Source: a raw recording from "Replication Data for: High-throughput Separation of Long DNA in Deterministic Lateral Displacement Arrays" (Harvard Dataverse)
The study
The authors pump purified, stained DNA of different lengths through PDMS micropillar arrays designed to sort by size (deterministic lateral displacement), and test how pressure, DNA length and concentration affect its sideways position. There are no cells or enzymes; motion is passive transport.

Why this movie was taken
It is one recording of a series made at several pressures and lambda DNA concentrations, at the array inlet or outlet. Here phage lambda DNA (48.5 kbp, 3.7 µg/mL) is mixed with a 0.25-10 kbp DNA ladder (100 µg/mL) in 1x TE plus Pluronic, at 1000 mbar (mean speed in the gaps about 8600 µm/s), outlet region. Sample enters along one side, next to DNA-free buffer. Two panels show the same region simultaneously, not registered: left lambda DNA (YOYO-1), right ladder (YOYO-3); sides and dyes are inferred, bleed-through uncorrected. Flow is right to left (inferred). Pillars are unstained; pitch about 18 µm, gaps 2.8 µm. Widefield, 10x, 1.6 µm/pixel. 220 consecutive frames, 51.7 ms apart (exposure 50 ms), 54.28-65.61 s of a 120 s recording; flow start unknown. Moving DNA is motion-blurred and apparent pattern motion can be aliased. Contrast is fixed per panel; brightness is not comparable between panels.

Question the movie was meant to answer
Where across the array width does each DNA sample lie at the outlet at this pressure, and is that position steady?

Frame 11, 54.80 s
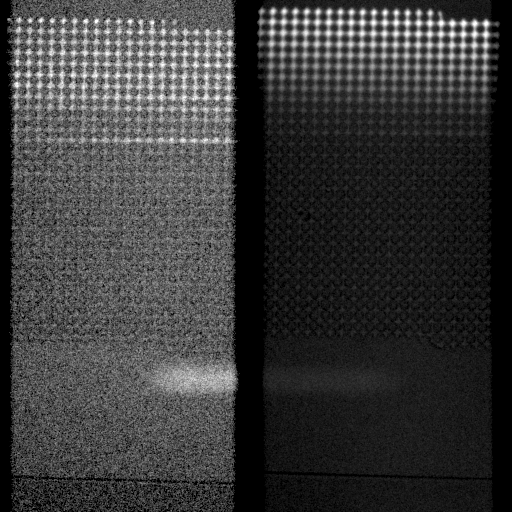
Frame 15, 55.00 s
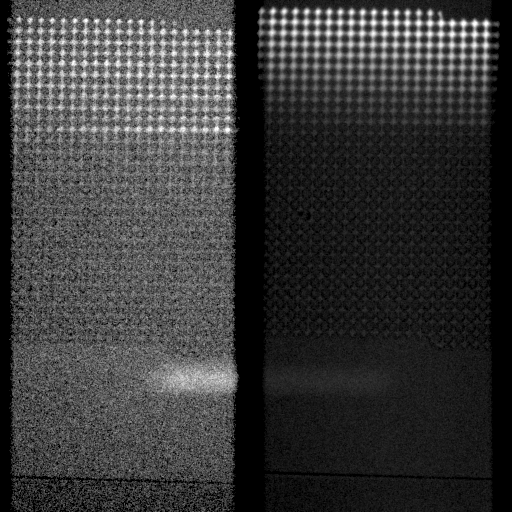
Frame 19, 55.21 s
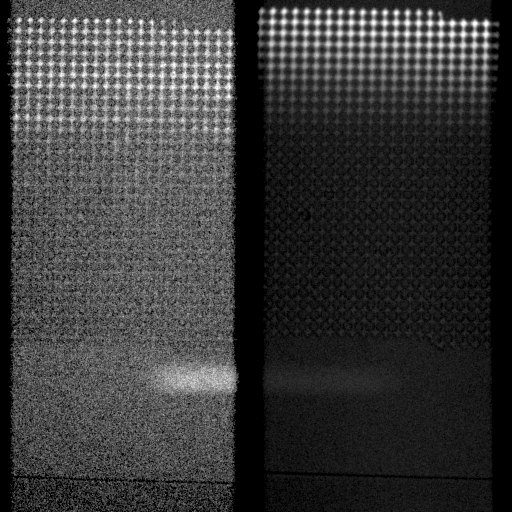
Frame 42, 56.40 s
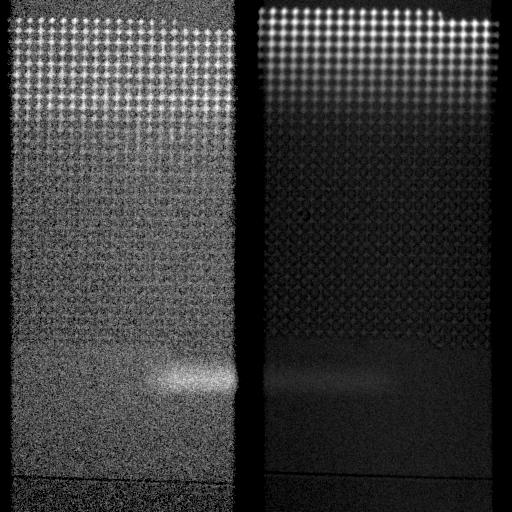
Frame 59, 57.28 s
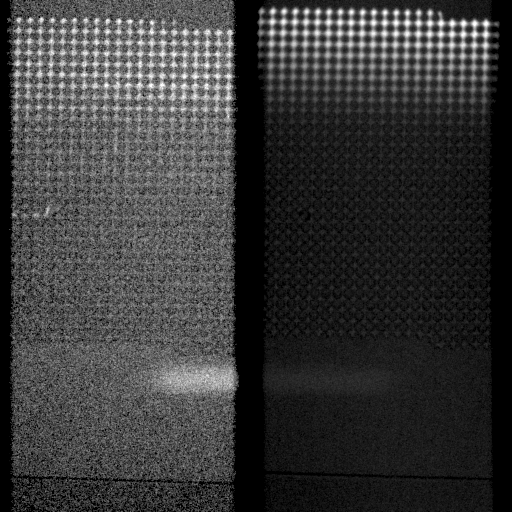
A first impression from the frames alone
Dilute lambda DNA travels in single-lane trains hundreds of micrometres long. Seen: single lanes brighten, usually from the upstream end, for about 50-150 ms and then empty (e.g. 54.90-55.16, 61.37, 61.73, 64.94-65.20 s). Trains occur deep in the band as well as at its edge. Inference: at about 3 mm/s this means hundreds of micrometres of DNA-rich fluid, far longer than one stretched lambda molecule (about 20 µm) and too strong for chance grouping when hundreds of molecules share a lane. Elastic concentration waves are described in pillar arrays at about 400 µg/mL lambda, roughly a hundred times this lambda concentration. Here 100 µg/mL of short ladder is also present. Either bunching can occur in a far more dilute long-DNA solution than expected, or clumping or inlet effects create the trains.

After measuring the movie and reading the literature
Dilute DNA arrives in single-lane slugs
In one 11-second excerpt, dilute long viral DNA leaves a pillar array in bursts within single lanes, and at least three in ten of the bursts last too long to be the smear of one small moving clump.

The tests that would decide the cause could not be run: no inlet recording, lambda-alone sample, bead control or millisecond exposure was available, and only 11.3 s of a 120 s recording was seen. What follows establishes a pattern, not a mechanism.

Phage lambda DNA leaving this sorter does not flow as an even stream. In single-lane kymographs, bright slugs sweep from right to left with signal CV of 8-30% in lanes 2-10. The first reader's observation holds, but narrower than stated. Exposure fills almost the whole frame interval, so a compact body also draws a long line; one particle does exactly that. Of 170 bright runs, 86 last one frame and 33 last two, which blur can explain or might explain; 51 last three to seven frames, which one compact body cannot. The clearest slug, in lane 9, is about 0.5 mm at 3 mm/s, a speed that is itself uncertain.

Could processing have made this? Lane averaging, depth projection and bleed-through between lanes blur slugs but should not make them move. A molecule changing lane could make a train seem to begin or end. A short excerpt limits how well strength and lane correlation are known.

Ladder in lanes 0-5 is steady (0.4-3.4% CV). In lanes 6-10, the ladder panel fluctuates 5-13%, mostly in step with lambda; I take this as dye bleed-through, but ladder in the slugs is not excluded. Lanes are nearly independent in the main movie (mean r 0.05), though not at 100 mbar (r from -0.78 to 0.94). With steady empty regions this makes pump or lamp pulses unlikely for the main movie.

The pattern is present in 3 of 4 other movies: dilute at 200 and 100 mbar, and 230 ug/mL at 50 mbar. It is weak at 10 mbar, where little fluid passed. Each condition is one movie.

I favour lambda transiently held together, or held up and released (about 45%), because stalling bodies are visible at 200 mbar. Uneven inlet supply is a serious rival (about 27%). Elastic bunching is less likely (about 13%): dilute slugs do not strengthen from 100 to 1000 mbar, although the 230 ug/mL sample strengthens from 10 to 50. Concatemers were reduced by heating and quick cooling.

The nearest paper is the source itself, which reports lengthwise variation of about 0.5 mm for T4 DNA far above overlap and calls its dilute T4 stream stable. Single-lane slugs of dilute lambda are not described there, though Video S2, not viewable here, may show them.

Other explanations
- Uneven inlet supply drawn out along lanes: about 27%. Deciding test, an inlet movie, could not be run. Against: weak pattern at 10 mbar with 230 ug/mL after matching travelled length (15-19% versus 1-7%, lanes 20-24), but only about 0.6 mm of fluid passes in that movie and slow flow allows more smearing. Speed spread within a lane should stretch an inlet slug (inference).
- Elastic concentration bunching in dilute solution: about 13%. For: at 230 ug/mL the pattern strengthens from 10 to 50 mbar. Against: with dilute sample 100 and 200 mbar are at least as strong as 1000 mbar, and lanes in the main movie do not act together. No spectrum computed, no flow field measured.
- Pre-existing clumps or residual concatemers alone: about 11%. Fits the 86 one-frame and perhaps the 33 two-frame events; needs strings of clumps for the 51. Methods: lambda was heated to 65 C for 10 min and quick-cooled to remove concatemers.
- Pump, lamp or camera pulses: about 3%. Against: empty-region CV 1.0%, ladder-panel CV 0.8%, lanes out of phase in the main movie. For: the band mean follows the ladder panel (r 0.73; bleed-through could do this) and the empty region weakly (r 0.36). In the 100 mbar movie the empty region drifts 3.0% and follows the band (r 0.77).
- Chance grouping or motion blur alone: about 1%.

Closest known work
- Nearest: PMC9611613 (source, opened): same device, lengthwise concentration variation of about 0.5 mm, for semidilute T4 at high flow.
- PMC10603618 (opened, passages): device-wide concentration waves of 400 ug/mL lambda in pillar arrays, with a De threshold.
- PMC10893274 (opened, passages): waves of 400 ug/mL lambda (C/C* about 4) in three array geometries.
Left as new: the pattern within single lanes, at C/C* about 0.07, with 100 ug/mL ladder present, in 3 of 3 dilute movies opened. Its cause is not new knowledge, because it is unknown. Searches on dilute bunching, retention and release, and particle trains gave nothing closer. The group's earlier wave paper, cited by both later papers, was not found in the open set and not read.

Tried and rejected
- Motion blur as full explanation: rejected for 51 of 170 runs, kept for 86, undecided for 33.
- Reading the lane-5 event as one 1-mm slug: withdrawn, it has dips.
- Lane independence as a general rule: withdrawn. It holds in the main movie; at 200 mbar lane pairs reach r 0.60, and at 100 mbar they range from -0.78 to 0.94 in an 11 s window with few, long slugs.
- Growth of slugs within the field: none found.
- Fluctuation rising with flow in dilute sample: not found; at 230 ug/mL it does rise from 10 to 50 mbar. Raw spatial CV at 10 mbar is still 3-25%, so short structure exists there.
- Background choice: at 100 mbar signal in lanes 0-2 goes negative after subtraction, so low-signal CVs there are unusable.
- Counting molecules per slug: left out, depth and bleed-through unknown.
- Not run: shuffle null for run lengths, single-pixel dwell, spectrum, inlet, lambda alone, beads, short exposure, full 120 s.

